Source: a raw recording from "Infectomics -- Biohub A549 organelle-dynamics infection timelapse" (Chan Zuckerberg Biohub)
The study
Live A549 human lung adenocarcinoma cells carrying fluorescent reporters are imaged in 3D over time on Mantis, a combined label-free and light-sheet microscope, with or without virus. With this marker the archive holds 30 Zika fields (MOI 5, five wells) and 6 uninfected fields (one well).

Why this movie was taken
It is one field of that collection, made to record organelle dynamics during infection; it was not chosen for what it shows. Zika virus, MOI 5, well B2. Left panel: fluorescence, green = TOMM20 (mitochondria), magenta = pAL17 (viral infection reporter). From general knowledge, not the record: flavivirus sensors of this kind are anchored in the endoplasmic reticulum and move into the nucleus once the viral protease cuts them. Right panel: label-free phase, same field, one plane. 61 frames, 30 min apart, from 5 h to 35 h after infection (taking the archive's 'hours post perturbation' as the first frame); 0.227 µm per pixel. Fluorescence is a projection that may not span the full cell depth, shown with gamma 0.7 and fixed contrast; the brightest parts can saturate. Bleaching, drift and focus are uncorrected.

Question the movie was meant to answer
Do the mitochondria, the reporter's brightness and location, and the cells' shape and number change over these hours, and if so when and in which cells?

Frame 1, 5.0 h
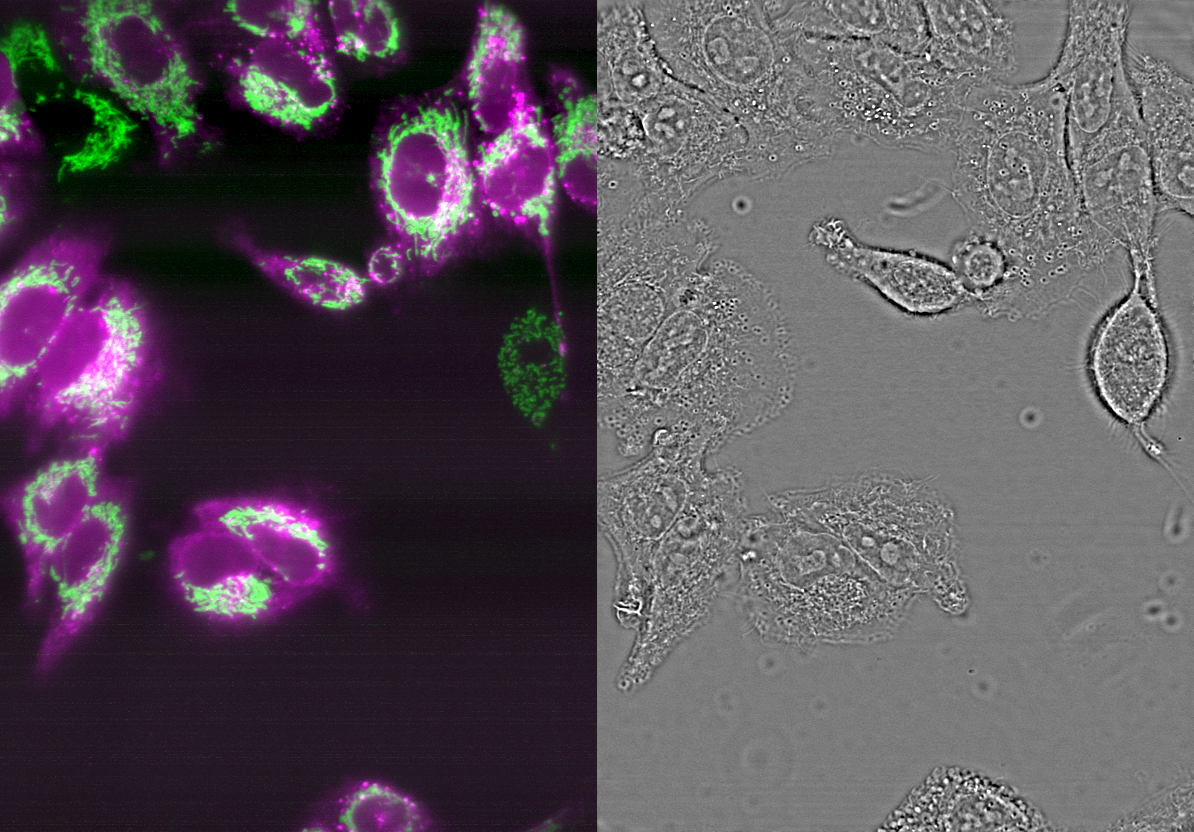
These A549 lung epithelial cells are at an early stage of possible Zika infection, and most still look healthy: they lie spread in islands, with phase showing intact nuclei, nucleoli and a granular cytoplasm. TOMM20 sits in the mitochondrial outer membrane and outlines threadlike networks packed around the nuclei, a shape normally kept by balanced fusion, fission and transport along microtubules.

Flaviviruses translate their genome at the ER, where the NS2B-NS3 protease cuts the polyprotein and membranes are remodelled for replication. If pAL17 works like other ER-anchored sensors, that protease would free it to enter the nucleus. The experiment asks whether this happens cell by cell, and whether mitochondria and cell survival change with it.

At 5 h, many cells already carry reporter both around and over the nucleus. I would not call that infection yet: uncleaved leakage or projected signal from above and below the nucleus could give the same look, so a later rise within a cell matters more. Reporter level differs widely, and a few TOMM20-positive cells have almost none, so they may be unable to report infection. Two compact, spindle-shaped cells stand apart, one with short, dotlike mitochondria and the other touching a small round body; they may be poorly attached, migrating or stressed.

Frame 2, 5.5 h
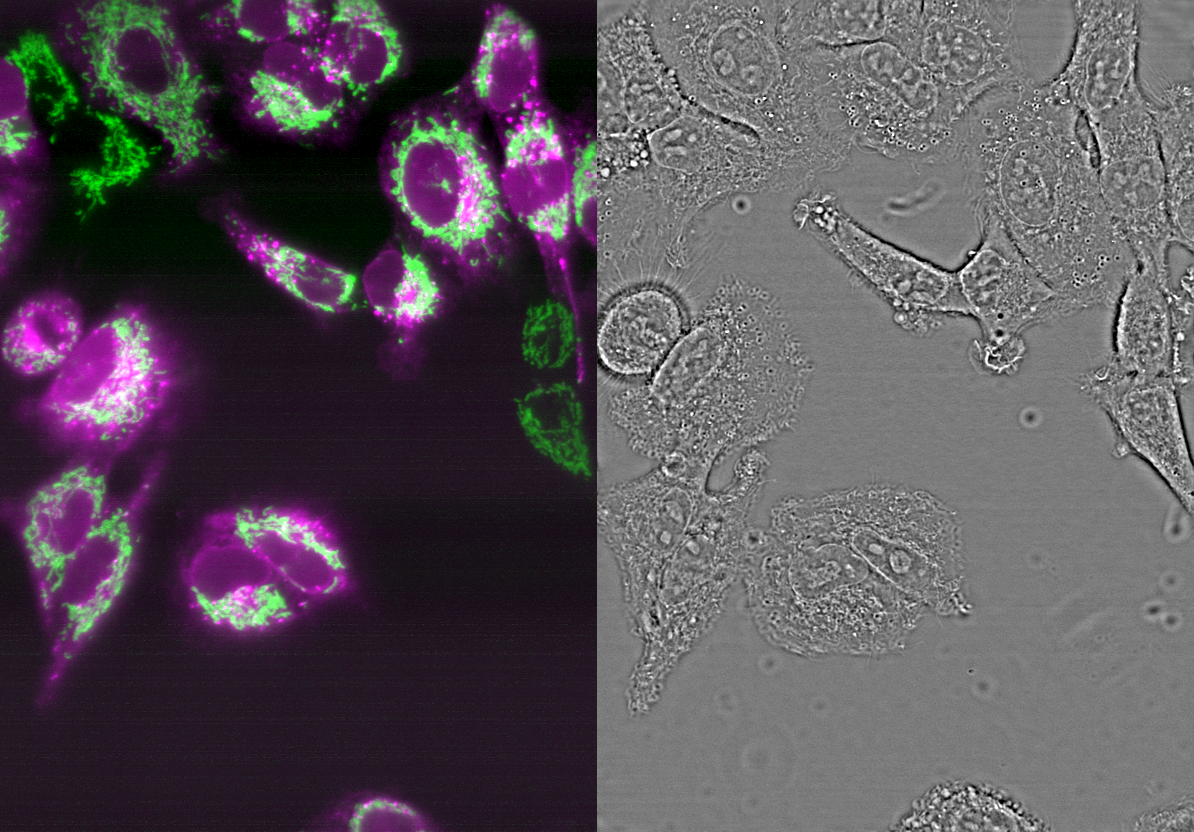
The cells are dividing and remodelling their adhesion, with no clear infection response yet. The reporter-poor spindle cell with dotlike mitochondria has been replaced by two smaller neighbours, both TOMM20-positive and nearly reporter-free, so it most likely divided. That corrects my suggestion of stress: in other cells, mitotic CDK1 activates Drp1, which breaks mitochondria into pieces that can be shared between daughters.

In the bright pair at the island edge, one flat cell has rounded up within 30 min, leaving fine retraction fibres, and its mitochondria are now short fragments. Its reporter has lost the nuclear outline and surrounds a darker area, perhaps condensed chromosomes after the nuclear envelope opened. Mitosis is my first reading; early detachment is possible until it divides or dies.

The small round body has spread into a cell with a visible nucleus, perhaps a recent daughter of its elongated neighbour. Most other cells keep networked mitochondria and a similar reporter pattern. Since mitosis itself mixes nuclear and cytoplasmic contents, reporter shifts in dividing cells are not evidence of viral protease.

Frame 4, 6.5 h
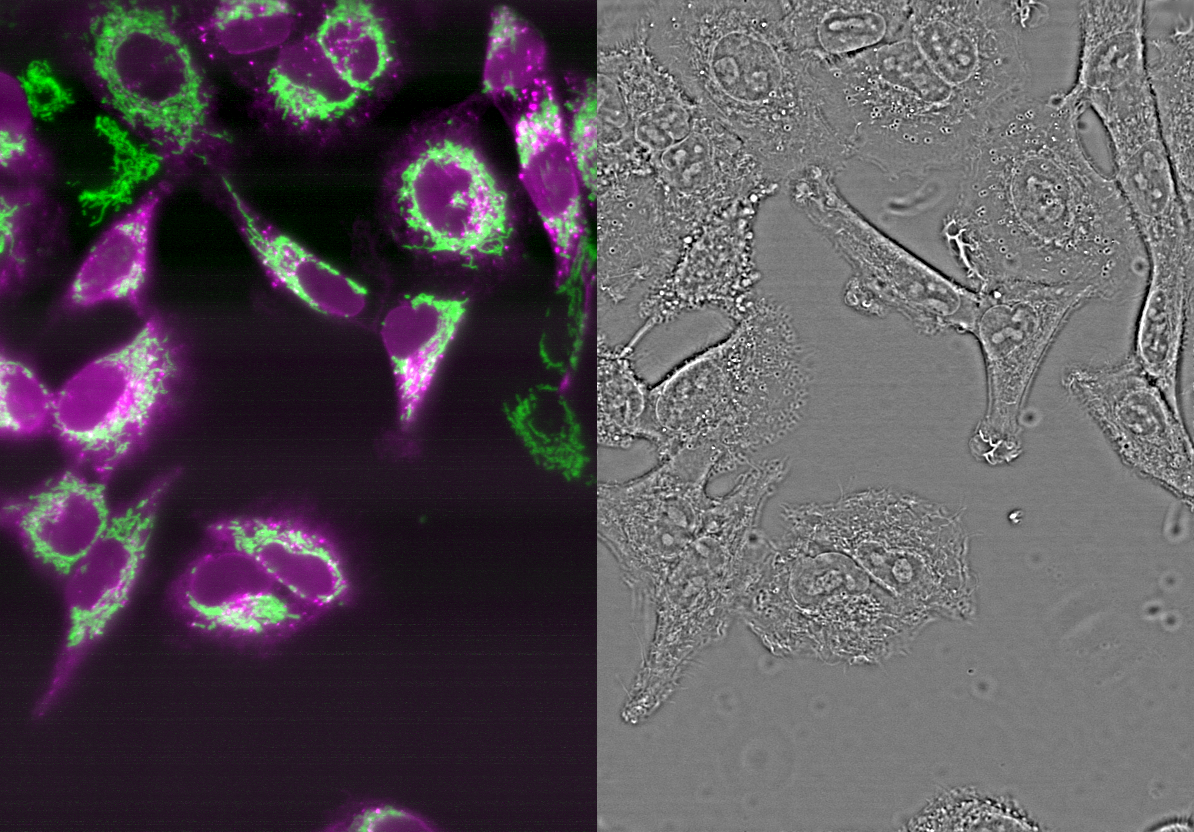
The rounded cell has completed mitosis, which rules out the early detachment I had left open. By 6.0 h two cells have replaced it, and by 6.5 h both daughters have flattened, the upper one tapering toward neighbouring cells. Reporter again fills their nuclei, where the mother had a dark central area. The nuclear envelopes have probably re-formed and imported or trapped reporter, so this nuclear signal follows division and does not by itself indicate viral protease activity.

The small cell beside the spindle cell blebs and contracts at 6.0 h, then stretches into a wedge with a ruffled tip, so it is remodelling its adhesions rather than dying. The spindle cell now has long mitochondria running into its thin process, probably along microtubules, and its nuclear reporter is clearer, though a flatter shape could explain that.

Among non-dividing cells I see no convincing nuclear switch or widespread mitochondrial fragmentation. Division and migration still dominate.

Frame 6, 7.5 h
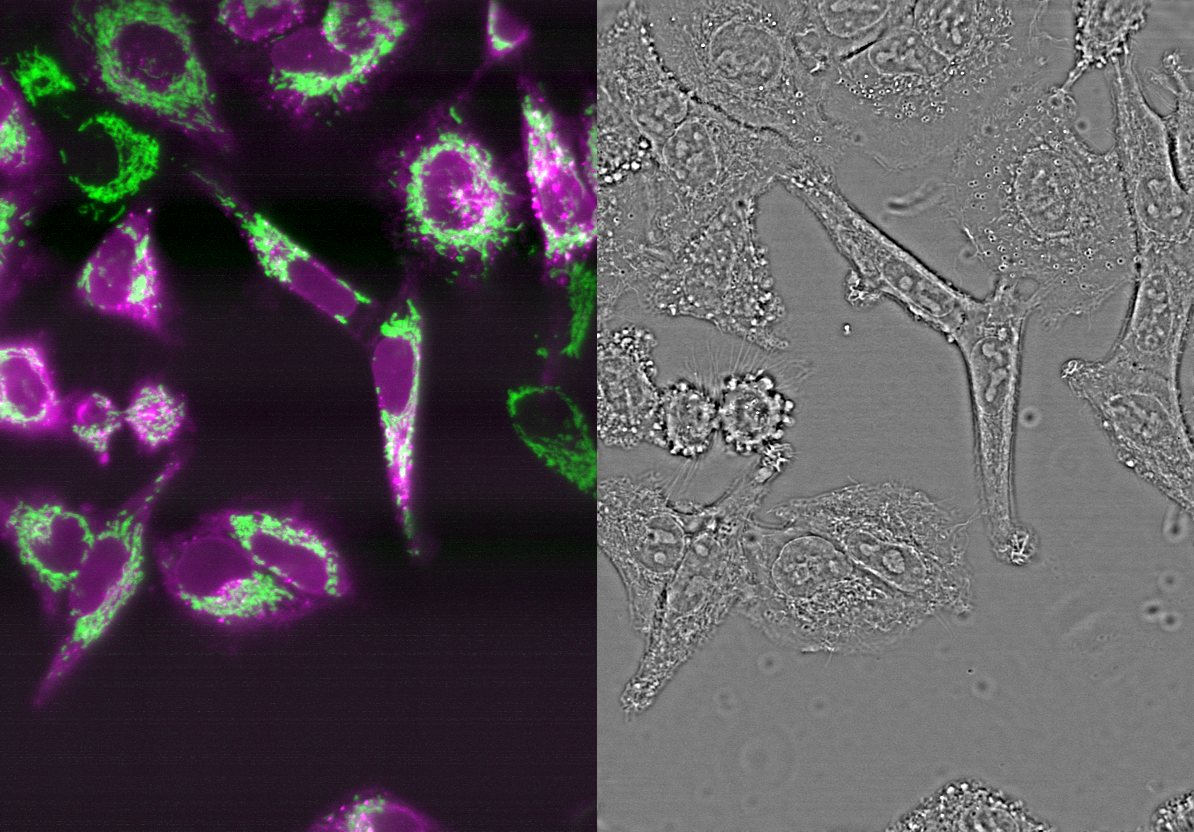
The flat, reporter-bright cell in the left-hand island divides, so cells are still cycling at 7.5 h. At 7.0 h its edges pull in and the even reporter over its nucleus becomes patchy, probably because the nuclear envelope has opened around condensed chromosomes. By 7.5 h two round, blebbing daughters are joined by a narrow bridge, consistent with late cytokinesis. Both inherit short mitochondria, and retraction fibres still mark where the mother was attached. The reporter change again belongs to mitosis.

The wedge-shaped cell has polarized, its ruffled tip advancing while the opposite end stays against the spindle cell. Its mitochondria and reporter-bearing spots extend into the process, probably along microtubules as actin drives the tip forward.

A cell in the upper right strand contracts and is left joined to its neighbour by a thin tether; that could be mitotic entry or simple retraction. Elsewhere, non-dividing cells show no clear new nuclear reporter and no general loss of mitochondrial networks.

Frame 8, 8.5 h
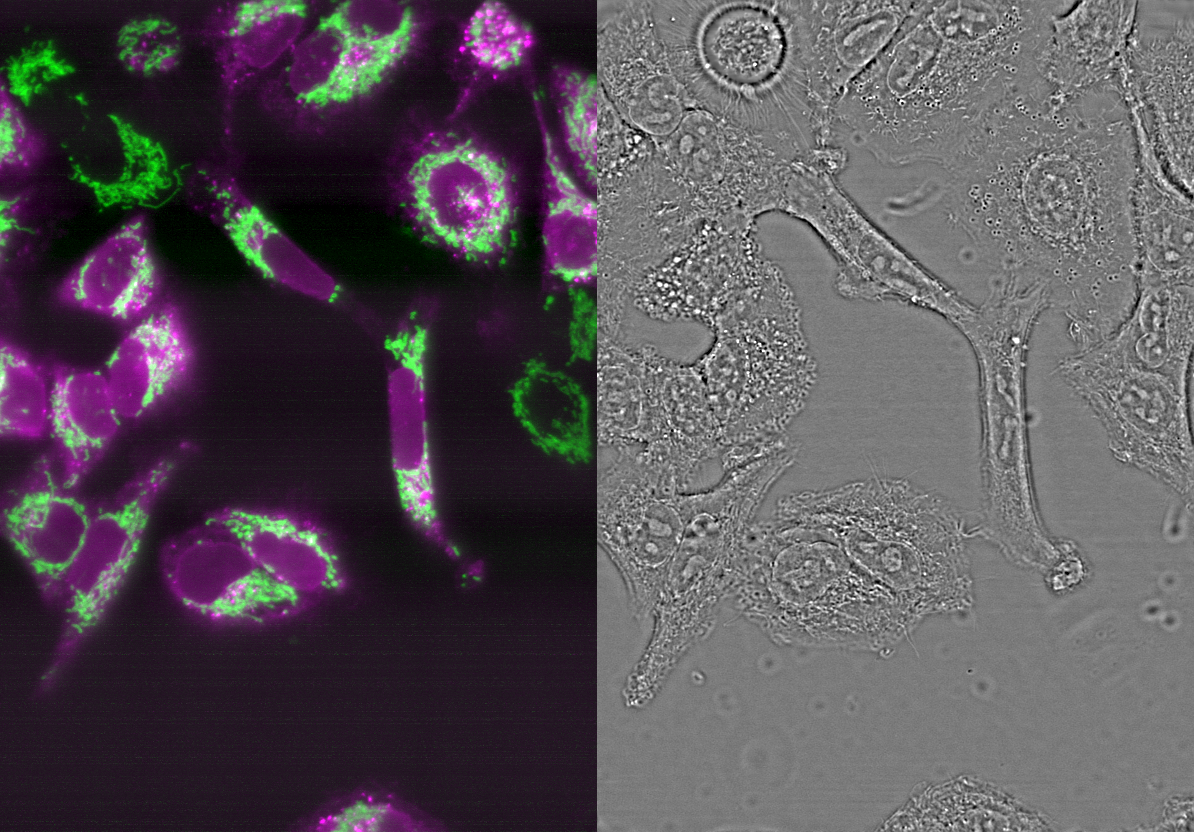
The culture is still cycling normally at 8.5 h. The two daughters in the left-hand island have left mitosis: by 8.0 h they have lost their blebs and spread, and reporter fills their smooth nuclei. By 8.5 h they have flattened against neighbouring cells with a broad leading margin, and their mitochondria again surround the nuclei. As before, this nuclear reporter follows envelope re-formation.

A large cell in the upper left, still flat at 8.0 h, is a sphere ringed by retraction fibres at 8.5 h, with mitochondria scattered as short pieces. It is probably in mitosis, though division has yet to confirm this.

The wedge-shaped cell keeps stretching between its neighbour and its advancing tip. Its nucleus becomes longer and narrower, probably squeezed by tension in the actomyosin cytoskeleton, and its mitochondria gather at both ends.

The contracted cell in the upper right strand looks flatter in phase without a visible division, so simple retraction gains support. Non-dividing cells still show no clear new nuclear reporter.

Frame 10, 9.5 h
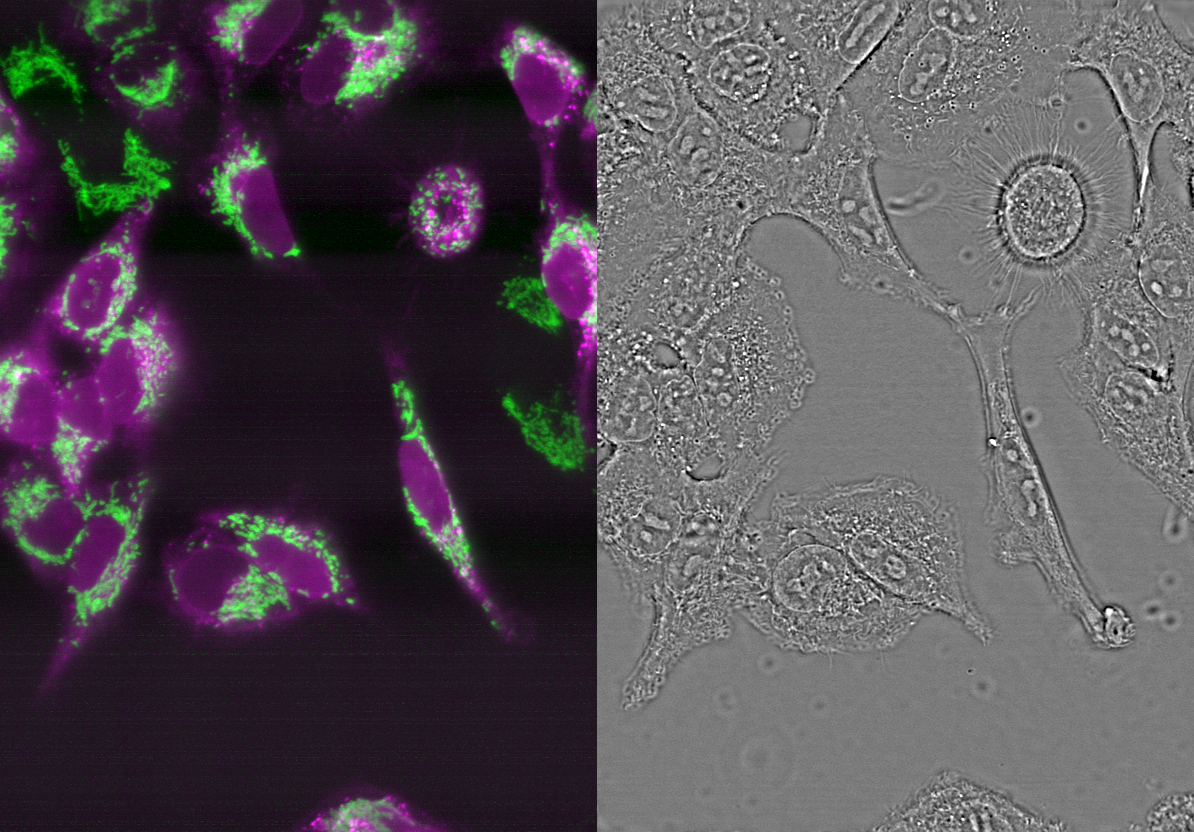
Cell division still dominates at 9.5 h. The rounded, reporter-poor cell in the upper left has divided: two mitochondrial masses and a blebbing outline appear at 9.0 h, and two nucleated cells lie flat there by 9.5 h, confirming mitosis.

The large spread cell beside the right-hand strand now rounds up. It still has a ring of networked mitochondria and a nuclear reporter outline at 9.0 h. By 9.5 h it is a sphere held by radiating retraction fibres, with short, scattered mitochondria and reporter spots around a darker centre. This is probably mitotic entry, with Drp1-driven fission and nuclear envelope breakdown, though division is not yet seen.

The contracted cell in the upper right strand re-spreads with one nucleus, favouring simple retraction. Its nuclear reporter becomes distinct as it flattens, so geometry could explain that without protease cleavage.

The spindle cell shortens and broadens, while its wedge-shaped neighbour keeps stretching, its mitochondria now lining the nucleus. Other non-dividing cells show no convincing infection switch.

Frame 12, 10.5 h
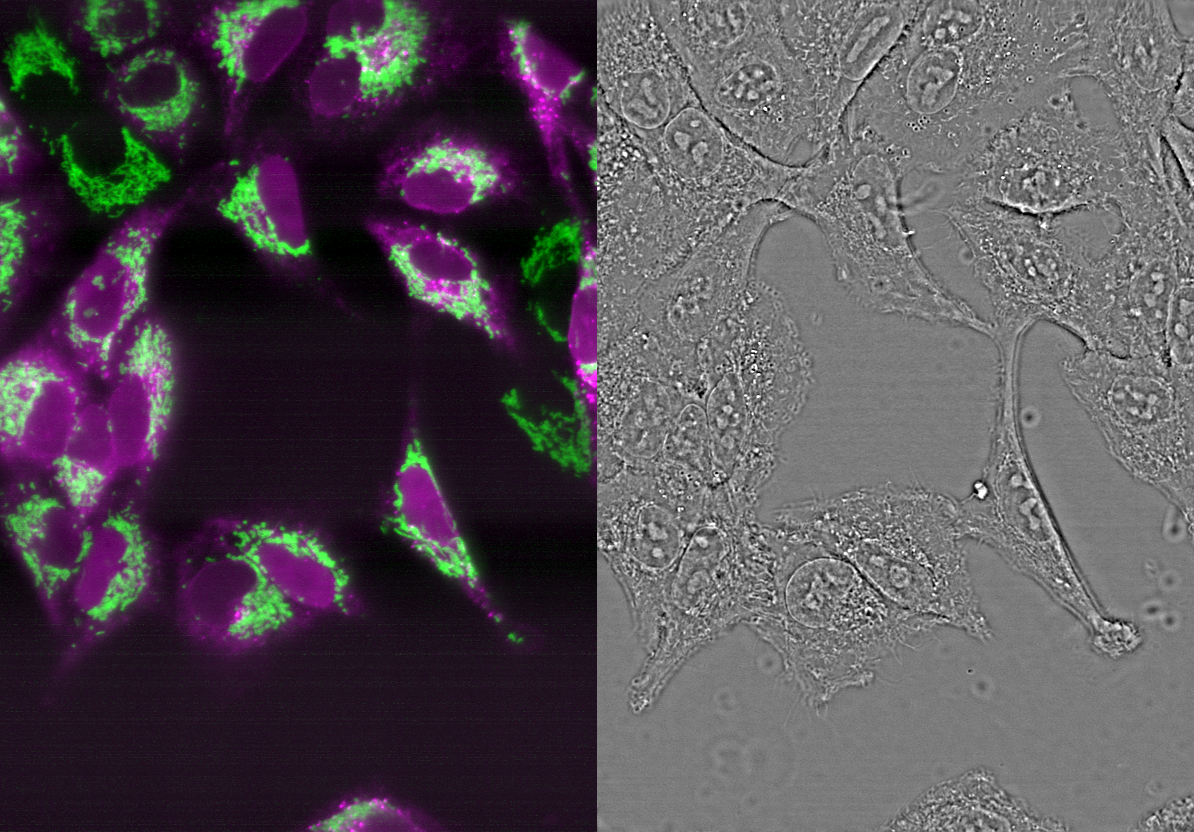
The large cell that rounded up by the right-hand strand has divided, confirming mitotic entry. At 10.0 h its daughters are still joined by a thin bridge, probably the midbody, and mitochondria already surround each re-formed nucleus. By 10.5 h both have flattened, with longer, partly networked mitochondria gathered on the side of the nucleus away from the sister. This fits a return to fusion once mitotic Drp1 activity falls. Reporter fills both nuclei, again explained by envelope re-formation, and the lower daughter keeps a bright patch beside its nucleus, perhaps clustered ER or Golgi membrane.

The stretched cell broadens around its nucleus while its upper process thins to a strand. It sends out a side protrusion that meets the neighbouring pair, so it is redistributing adhesions and traction; its nucleus looks less compressed, consistent with a change in tension. That pair also ruffles and extends its free margin.

Non-dividing cells show no sustained rise in nuclear reporter or general mitochondrial fragmentation, so infection remains unproven.

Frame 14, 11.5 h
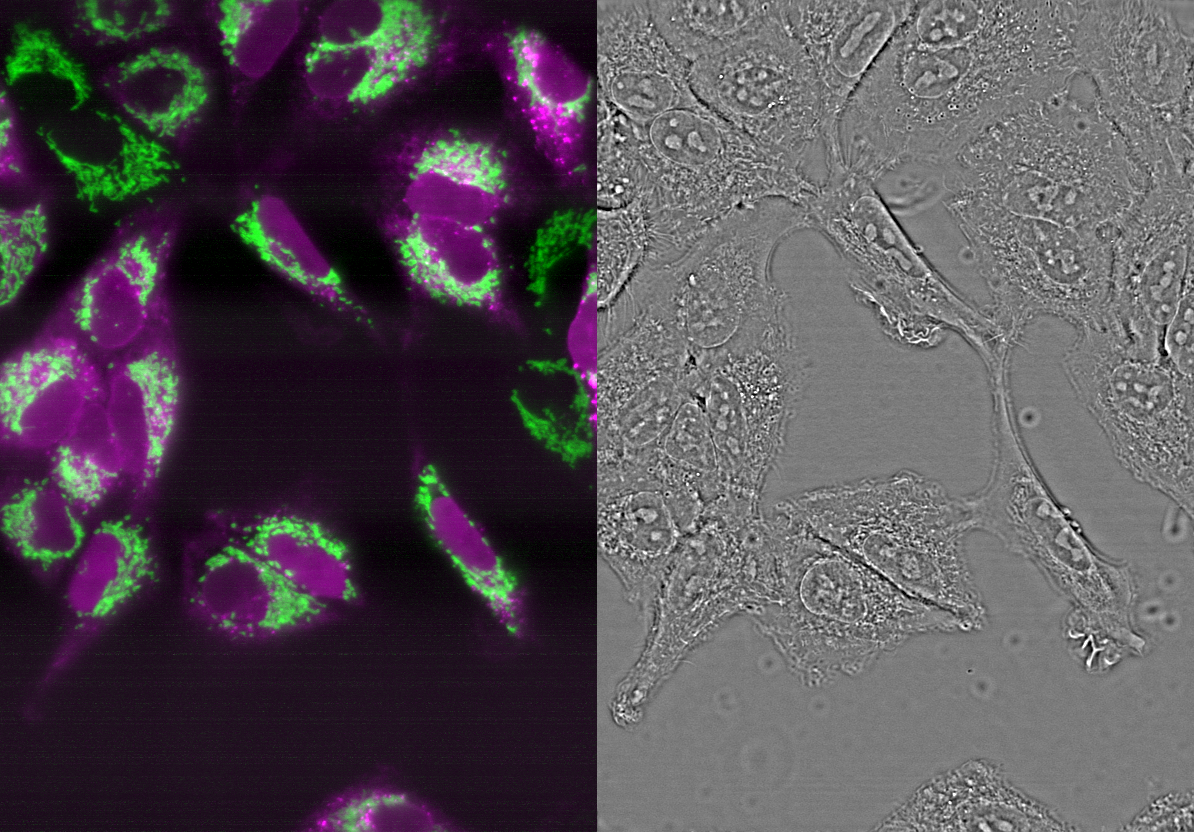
Migration and re-spreading now dominate, and no cell rounds up for division during this hour. The two newest daughters by the right-hand strand move back together, their nuclei almost touching by 11.5 h while networked mitochondria stay on the far sides. In phase they flatten into one continuous sheet, probably as cell-cell adhesion re-forms. The reporter patch in the lower daughter disperses, which suits temporary membrane clustering after mitosis.

The stretched cell moves its body and nucleus toward its ruffling free tip, leaving a long, thin rear strand. Its nucleus narrows again, probably as actomyosin pulls it forward against that attachment. The upper central cell likewise draws in from a triangle to a spindle; a ruffle forms along its side by 11.5 h and short mitochondria enter its lower process.

In the upper right corner, one cell broadens with conspicuous cytoplasmic reporter spots. These could be ER clusters or vesicles, but its nucleus does not brighten convincingly, so infection remains unproven.

